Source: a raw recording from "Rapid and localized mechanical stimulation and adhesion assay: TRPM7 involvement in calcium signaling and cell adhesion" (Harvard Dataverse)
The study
The authors built a device that briefly vibrates the gel beside a cell with a glass probe (about 207 Hz). They use it on human umbilical vein endothelial cells (HUVECs) to study calcium signalling, varying gel coating in one series and TRPM7 expression (siRNA) in another.

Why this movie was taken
It is one of many single-field recordings in the coating series, which compares full fibronectin, 5% fibronectin without crosslinker, and untreated gel. This gel (20 kPa polyacrylamide, 37 °C) is untreated, without crosslinker or fibronectin; no siRNA. Left: DIC. Right: same field, YPet/ECFP ratio of the Cameleon calcium sensor (higher means more calcium; blue <=1.5, cyan 2.0, green 2.7, yellow 3.7, red >=5). Brightness follows sensor fluorescence; colour in dim areas is unreliable. 40x widefield; pixel about 0.4 µm (inferred). The 16 frames are unevenly spaced, at 0, 30, 52, 82, 112, 142, 248, 253, 263, 273, 283, 293, 303, 333, 363 and 393 s. The stimulus falls in the unfilmed gap between frames 6 and 7; the probe, by protocol 6 µm from the cell edge, was then lifted, and its position is not logged. Fluorescence is smoothed and background-subtracted, without bleach or drift correction.

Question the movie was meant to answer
Does the calcium ratio of a cell on uncoated gel differ before and after local vibration, and if so where and for how long?

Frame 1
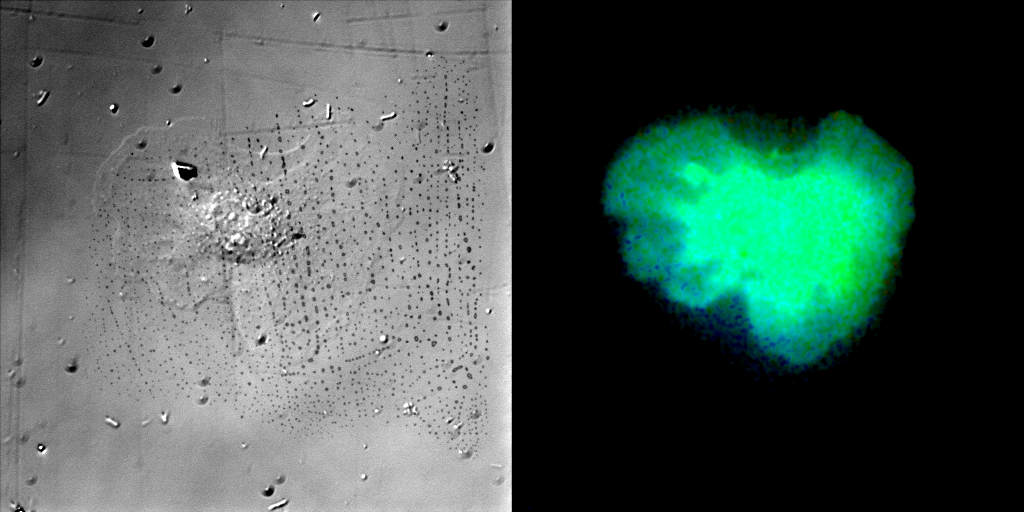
A single human endothelial cell is resting before any stimulus, its cytosolic calcium low to moderate apart from a slight local excess along one flank. Such a cell keeps free calcium far below the level outside by pumping it out across the plasma membrane and into the endoplasmic reticulum. Mechanical force can open membrane channels, possibly TRPM7, and the entering calcium may be amplified by store release before pumps clear it. Cameleon reports this balance: calcium-bound calmodulin folds the sensor, FRET increases and the YPet/ECFP ratio rises.

The experiment will shake the gel beside the cell, so force should reach it mainly through its adhesions. Without added fibronectin, integrin links may be sparse, yet the cell has spread about 120 µm wide, with broad thin lamellae around a granular, organelle-rich centre. It has therefore found some anchorage, probably on serum proteins or matrix it secreted itself.

Across most of the thicker cytoplasm the ratio is about 2.2–2.3. A patch some 20 µm across on the flank away from the granular centre reads 2.4–2.5, so calcium is probably slightly raised there. The sensor's brightness mostly reflects cell thickness, the thin margins are too dim to read reliably, and the small bright patch coincides with a particle. One frame cannot show whether the flank excess is fixed or passing.

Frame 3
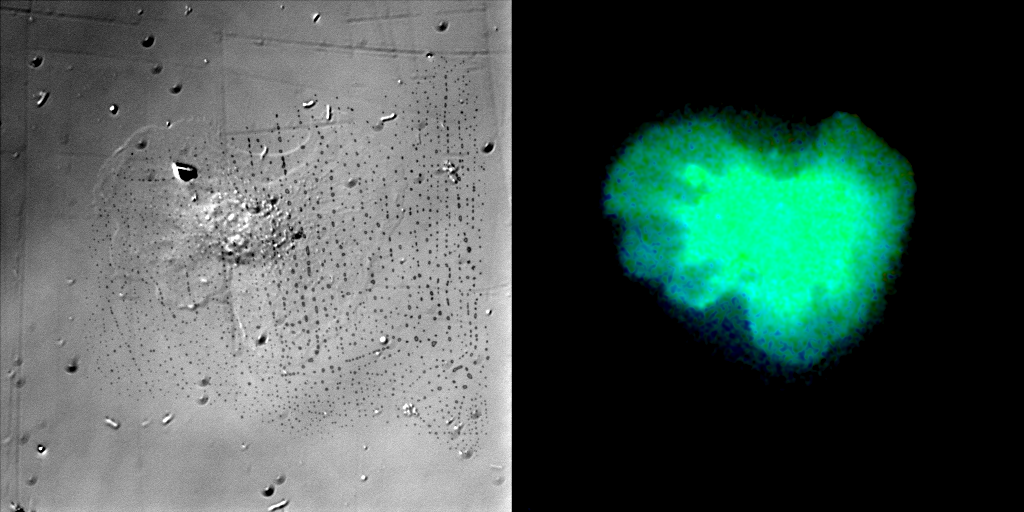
The unstimulated cell clears a small local calcium excess and is otherwise steady. The flank patch away from the granular centre falls from about 2.45 to 2.2 within the first 30 s and stays there, so it was a passing elevation and not a fixed feature of the cell. The rest of the thick cytoplasm holds at about 2.2–2.3 throughout. No spike or travelling front appears, though a brief one could fall between such sparse samples.

Pumps probably removed calcium left from handling or from a spontaneous local event. Photobleaching would lower the ratio across the whole cell, and the centre does not fall, so the flank's loss is best read as calcium. Resting calcium in this cell can therefore vary locally without vibration.

The main outline and lamellae hold their positions, so its anchorage looks stable over this minute. The small lobe below the granular centre is the exception: its rim gains sensor signal and a bright ridge sharpens along it in DIC without a large ratio change, probably as the edge ruffles and thickens.

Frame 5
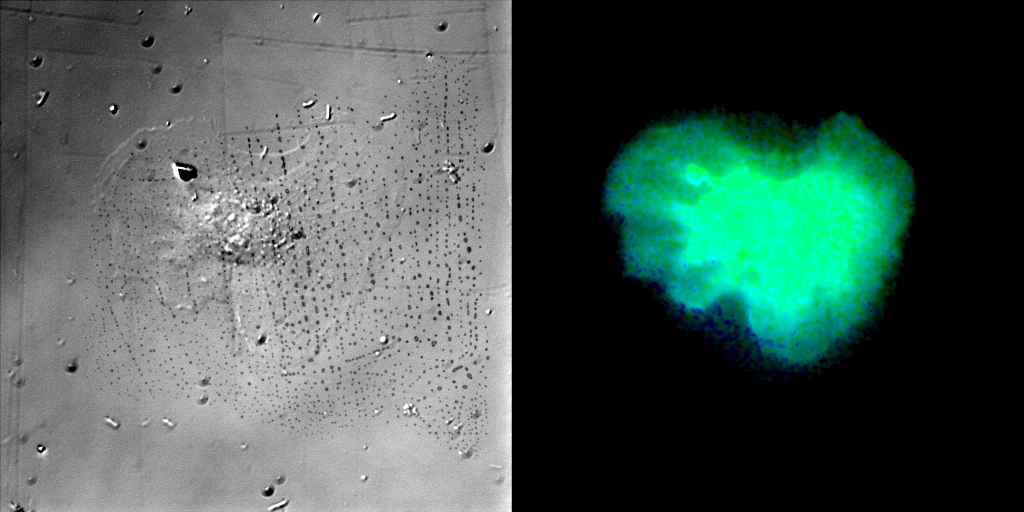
The unstimulated cell is at rest. Over the minute up to this frame (the fifth, 112 s on the recording schedule), its thick cytoplasm stays at a ratio of about 2.2–2.3, and the flank that was raised at the start remains level with the rest. Small dips in the lower lobe and edges are too little to separate from noise. No local spike or front appears in the sampled frames, so there is no sign of repeated oscillation, though brief events could be missed.

The central ratio has barely moved in nearly two minutes, so bleaching of one fluorophore is not distorting it noticeably. Leak into the cytosol and pumping out are probably close to balance.

The cell keeps its spread outline, so its anchorage still holds. The small lobe's edge keeps changing: its rim and DIC ridge fade by 82 s and partly return by 112 s, as expected of a ruffle that rises and falls repeatedly.

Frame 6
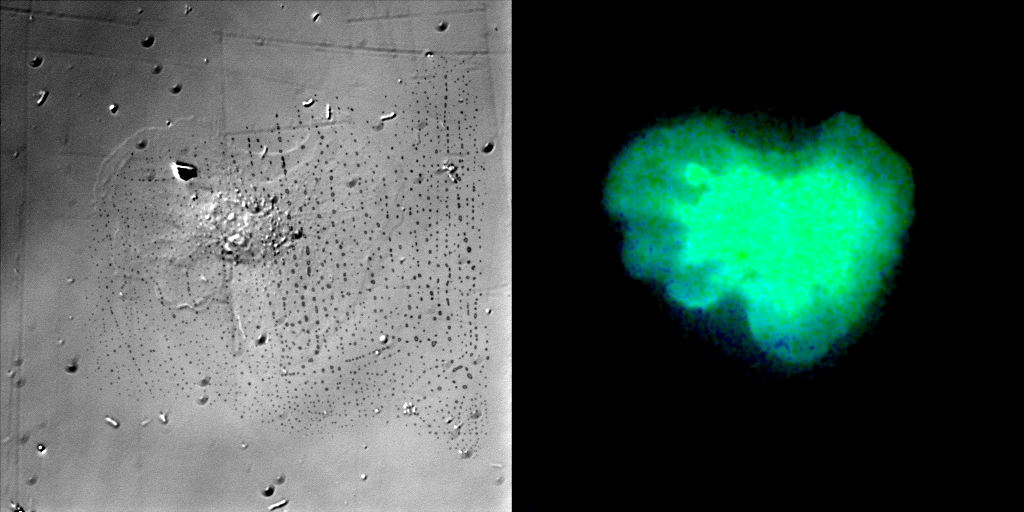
The unstimulated cell keeps its calcium steady while part of its margin remodels. In this sixth frame, 142 s on the recording schedule and the last before vibration, the thick cytoplasm reads about 2.2–2.3, with no spike, front or consistent regional change. Leak and pumping therefore look balanced, giving a usable baseline, although short events between samples remain possible.

The rim of the small lobe below the granular centre brightens again in the sensor signal, about as it had at 52 s, and a curved ridge marks the same place in DIC. Because the rim brightens without a clear ratio rise, it probably holds more cytoplasm rather than more calcium. The likely cause is a recurring ruffle: actin pushes the edge forward, and where it is weakly attached it lifts and folds back, which sparse adhesion on uncoated gel could favour. The matching sensor and DIC changes make true ruffling likelier here than a focus shift alone. The cell's overall spread area holds.

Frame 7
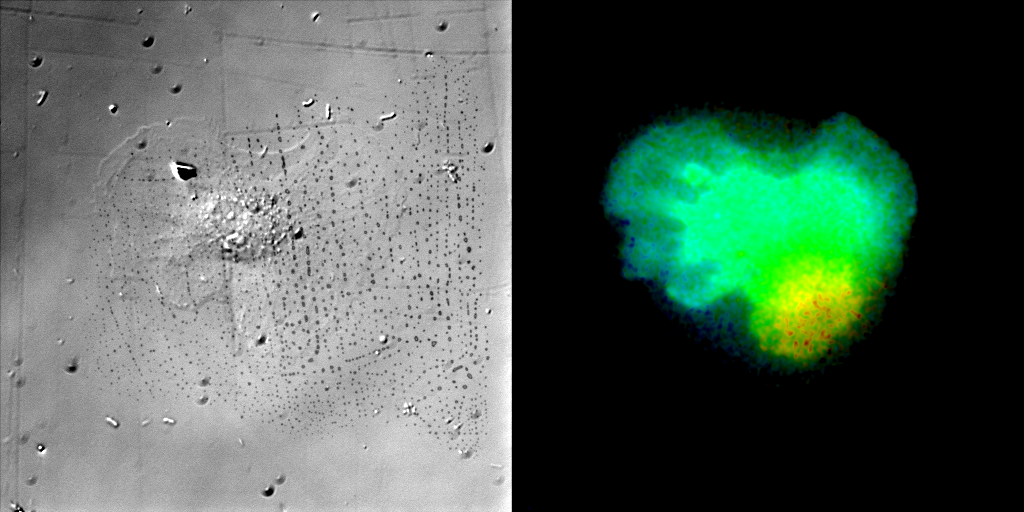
The cell now holds a strong but local calcium elevation. In this first frame after the vibration gap (248 s on the recording schedule), the large peripheral lobe across the notch from the small ruffling one has risen from about 2.2 to roughly 3.4–3.8. The ratio grades through about 2.7 toward the cell centre, which reads about 2.35, and the opposite margin is almost unchanged. About a fifth of the cell has risen by more than 20%. Bleaching cannot explain this one-sided rise, and a ratio largely cancels thickness.

The lobe's margin has also changed: its edge beside the notch was smooth with a bright DIC ridge and is now scalloped, with the ridge weaker. Its overall extent holds. The edge probably ruffled or was disturbed mechanically during the gap.

The lobe was probably nearest the probe, though its position is not logged. In HUVECs on fibronectin-coated gel, vibration more often raised calcium throughout the cell, and only about a fifth gave such local responses; these became the majority when store release was blocked (PMC3203865). Here force could have opened membrane channels, with little store release, while buffers and pumps confined the calcium. A spontaneous local rise or slight membrane injury remains possible. Because onset was unfilmed, this could be an expanding front, a sustained local source or the remnant of a wider response.

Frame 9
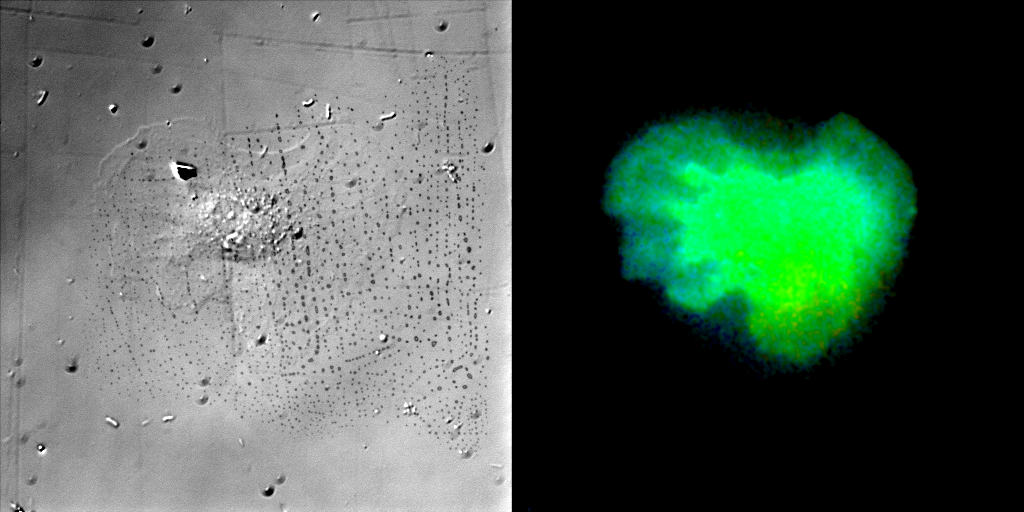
The cell is clearing its local calcium elevation while part of it spreads inward. Only 15 s of recording time has passed (248 to 263 s). The lobe falls from about 3.6 to 3.4 in the first 5 s and to about 2.8 by 263 s. Its thin tip clears soonest, already from about 3.5 to 3.0 by 253 s, so the highest ratio shifts inward. Over the same time the centre climbs from about 2.35 to 2.5, and the area raised by at least 10% grows from under a third to almost two-fifths of the cell. The far margins and small ruffling lobe rise only slightly.

A falling peak with a shallow rise beyond it suggests diffusion of free and buffer-bound calcium, including calcium carried by the sensor, while pumps remove some. The tip would clear first because thin cytoplasm has much pump-bearing membrane for its volume. A self-amplifying store-release wave would be expected to keep its height as it advanced, so any release here is probably weak. The strong source has apparently weakened or stopped, perhaps because channels closed after the stimulus. The rise elsewhere argues against the earlier idea that this was merely the remnant of a wider response.

The lobe keeps its outer extent, so there is no gross retraction, but its sensor signal starts to dim.

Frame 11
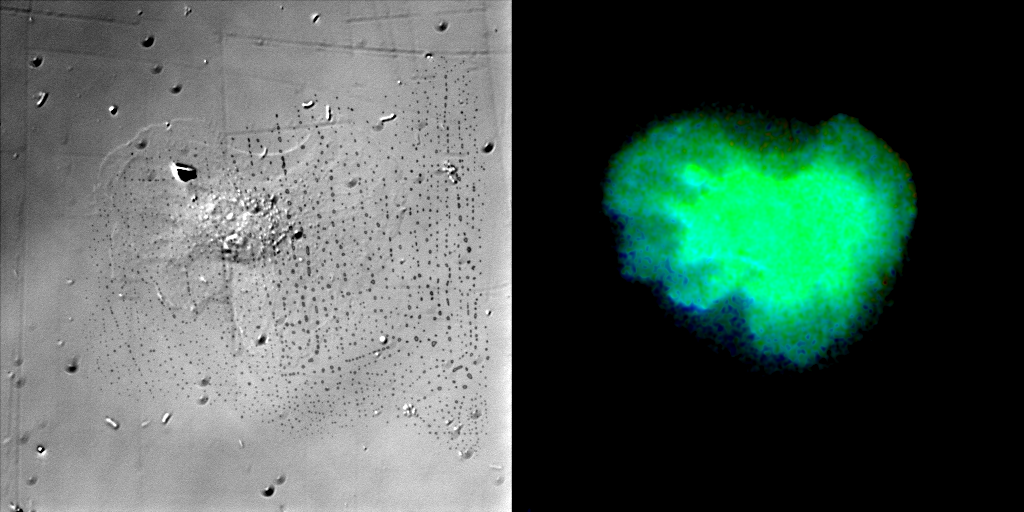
The cell has now cleared nearly all of its calcium elevation. In 20 s of recording time (263 to 283 s), the responding lobe falls from about 2.8 to 2.4 by 273 s, then to about 2.3. The gradient toward the cell centre disappears with it. The central cytoplasm also eases, from about 2.5 to 2.3–2.4, so calcium is no longer merely spreading: redistribution alone would keep raising the centre. Net removal now dominates, probably through plasma-membrane pumps and exchangers, ER uptake and perhaps mitochondria, though the movie cannot separate them. The lobe's steeper loss is too regional for bleaching.

No second rise appears in the sampled frames, and recovery argues against a persistent membrane leak or major injury. The small ruffling lobe shows no comparable response. The thin low-ratio band and bluish lower edges there at 283 s are probably not calcium: the two sensor channels match less well in that frame.

The responding lobe keeps losing sensor signal and is now more than a tenth dimmer than before vibration, while the rest of the cell stays as bright. Its scalloped edge smooths again. Cytoplasm has probably moved out of the lobe, thinning it.

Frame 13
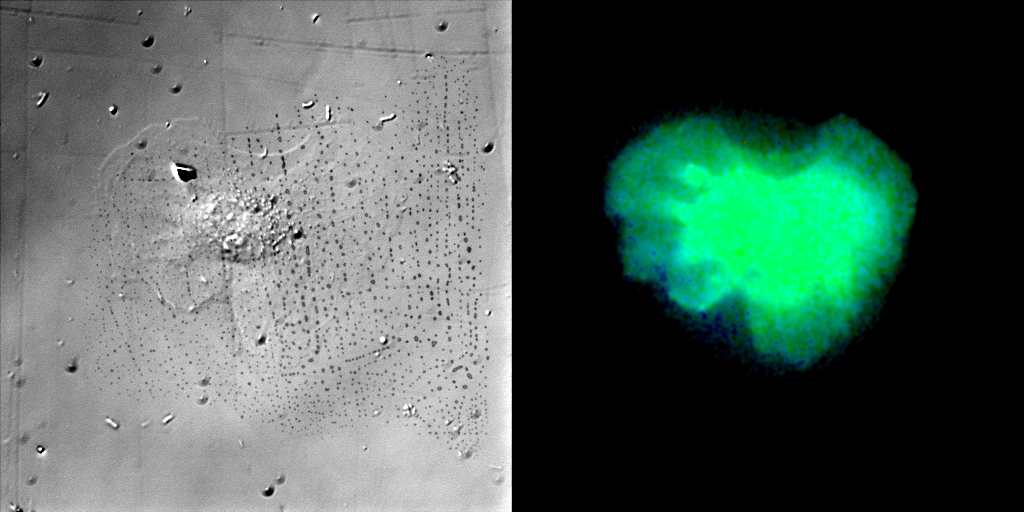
The cell has returned close to calcium balance and holds it. Over 20 s of recording time (283 to 303 s), the thick cytoplasm stays near 2.3–2.4. The lobe that responded reads about 2.3, then 2.4, then 2.3; the low first value may be partly a channel mismatch at 283 s, so a slow tail is likelier than a real second rise. The lobe and centre still sit about 4–5% above their pre-vibration ratios. Influx and removal therefore nearly match, and the large elevation was gone within about 35 s of first being seen. Its full duration is unknown because onset was unfilmed. Calcium still leaving buffers and the sensor could supply this small remainder.

The small lobe keeps remodelling after calcium settles. Its outer rim is brighter and its DIC ridge sharper by 303 s, without a clear ratio increase, so the edge has probably ruffled and thickened again. Because similar ruffling preceded vibration, it need not be a response to it.

The large lobe stays dim, and its thicker part now ends about 3 µm further in than before vibration while its outer limit holds. It has probably thinned without letting go of the gel.

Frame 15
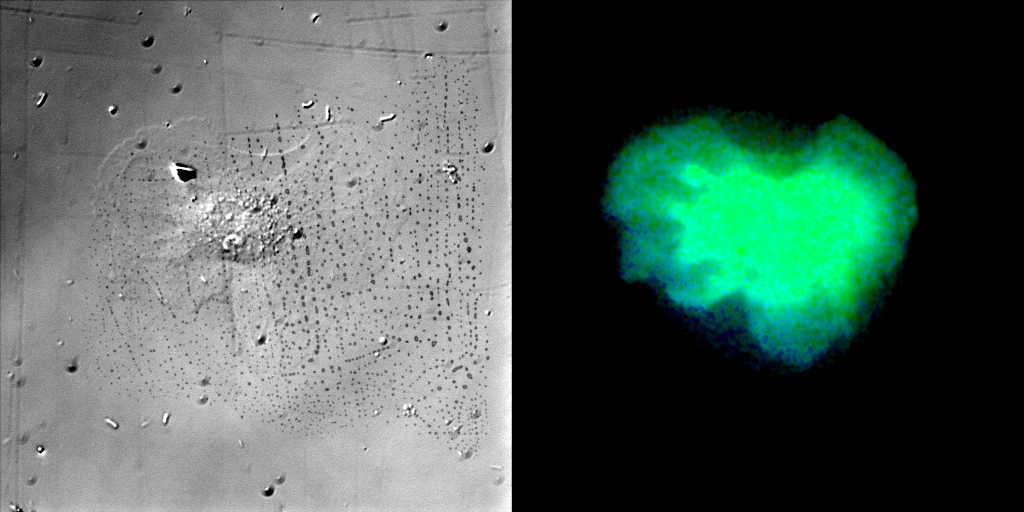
The cell probably produces a small, brief second calcium rise while its overall balance holds. At 333 s on the recording schedule, the outer flank of the lobe that responded reaches about 2.6–2.7 in a coherent patch, from about 2.3. By 363 s it has eased to about 2.4, with the remnant at the edge. The lobe's tip does not join in, and the thick cytoplasm stays near 2.3, so nothing visibly spreads. The rise is modest and strongest in one frame, but a contiguous patch is harder to explain as pixel noise.

The patch is almost the same stretch of flank that was raised at 0 s, before any vibration. The cell probably let in a short pulse of calcium there, or released one from stores, which pumps and buffers then contained. Recurrence at a site active before the stimulus favours spontaneous local activity over sensitivity left by the vibration, though the latter may add to it.

The small lobe's rim dims and its curved DIC ridge fades while its interior stays as bright, so the ruffle has probably flattened again. The large lobe and its flank go on dimming slightly.

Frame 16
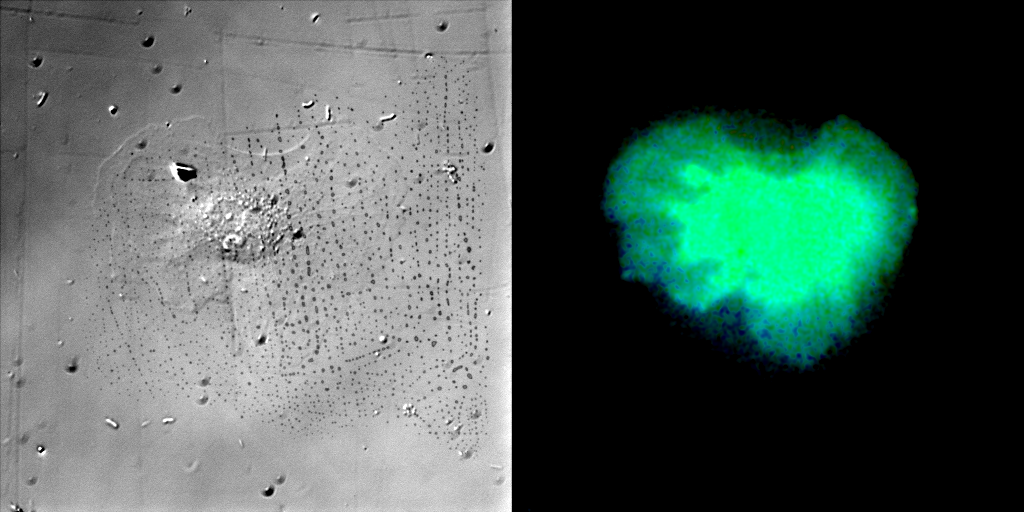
The cell ends the recording at calcium balance. The thick cytoplasm reads about 2.3 and the lobe that responded about 2.2. The faint remnant along its outer flank has gone, so the possible second rise left no lasting elevation and started no repeated oscillation in the sampled frames. Influx and removal match again, within about 2% of the level just before vibration.

For this cell, the ratio did differ after vibration, but mainly in one peripheral lobe, with a weaker, brief spread toward the centre, and it largely recovered within about 35 s of first being seen. The one-sidedness and the timing fit local mechanical entry of calcium, with little amplification from stores. With onset unfilmed and the probe position unlogged, cause, peak and full duration stay open.

The overall outline and spread area persist, so the cell has kept its anchorage without added fibronectin. The responding lobe nevertheless ends about a sixth dimmer in sensor signal than before vibration, while the rest of the cell is unchanged; it has probably thinned and not recovered its cytoplasm. One cell cannot show what the missing coating contributed.

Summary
Endothelial cells keep cytosolic calcium low by pumping it out of the cell and into stores; opening channels or stores raises it locally until buffers and pumps restore balance. On uncoated gel this cell stayed spread, with its thick cytoplasm steady at a Cameleon ratio of about 2.2–2.3 up to 142 s (recording-schedule times), apart from a small flank patch at 0 s (2.4–2.5) that cleared by 30 s. After the unfilmed vibration, at 248 s, one peripheral lobe read roughly 3.4–3.8, grading down toward the centre. By 263 s the lobe had fallen to about 2.8, its thin tip clearing first, while the centre rose slightly to 2.5. This pattern suggests diffusion from a weakening source, not a self-amplifying wave. By 283 s both were near baseline, so net removal had won. A small, brief rise on the earlier flank patch probably occurred at 333 s, and the cell ended balanced at 393 s. The responding lobe lost sensor signal and probably thinned. A separate small lobe ruffled before and after vibration, and the overall outline held.

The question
Partly. The ratio did differ: the large lobe rose from about 2.2 at 142 s to about 3.6 at 248 s, far beyond any baseline change, while the opposite margin changed little. The frames at 248, 253 and 263 s show the elevation and its shallow inward spread; those at 273 and 283 s show recovery. It therefore lasted at least 15 s after it was first seen and was essentially gone by 35 s, with a tail of a few per cent beyond 300 s. Onset, true peak and total duration fall in the gap, and the probe position is unlogged, so vibration is the likely but unproven cause. Earlier work on fibronectin-coated gel found whole-cell responses in 80% of HUVECs and local ones in 20% (PMC3203865). In three other uncoated recordings of this dataset the cells showed little or no lasting rise, and one fully coated cell responded throughout for minutes. That fits a role for the coating, but so few cells, with differing shapes and no sham, cannot establish it.

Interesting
First, the responding lobe's sensor signal falls progressively from 263 s and ends about a sixth lower than before vibration, although its outline persists and the rest of the cell stays as bright. Calcium-driven actomyosin contraction may have moved cytoplasm out and thinned it. Confidence is fairly high for the dimming, which is too regional for general bleaching, and low for the cause. Volume imaging with an inert dye would test it, with and without myosin inhibition; a non-fluorescent blebbistatin derivative (PMC4886532) or ML-7 is needed, because blebbistatin itself interferes with this sensor (PMC3203865).

Second, the brief rise at 333 s lies on almost the same patch that was raised at 0 s, before vibration. This favours a spontaneously active site over lingering mechanical sensitivity. A low-fibronectin cell in the same dataset also shows a late rise, at a margin away from its first response and over two minutes after recovery. Confidence is moderate for a real rise and low for its source. Faster imaging with sham controls, calcium-free medium and store depletion would separate entry from release.

Third, the small lobe repeatedly thickens and flattens without a matching calcium rise. Its ruffling may follow weak adhesion and local actin assembly, not bulk calcium. Confidence is moderate for ruffling and low for its independence from calcium. Imaging actin, adhesions and membrane-targeted calcium sensors on coated and uncoated gels would test this.

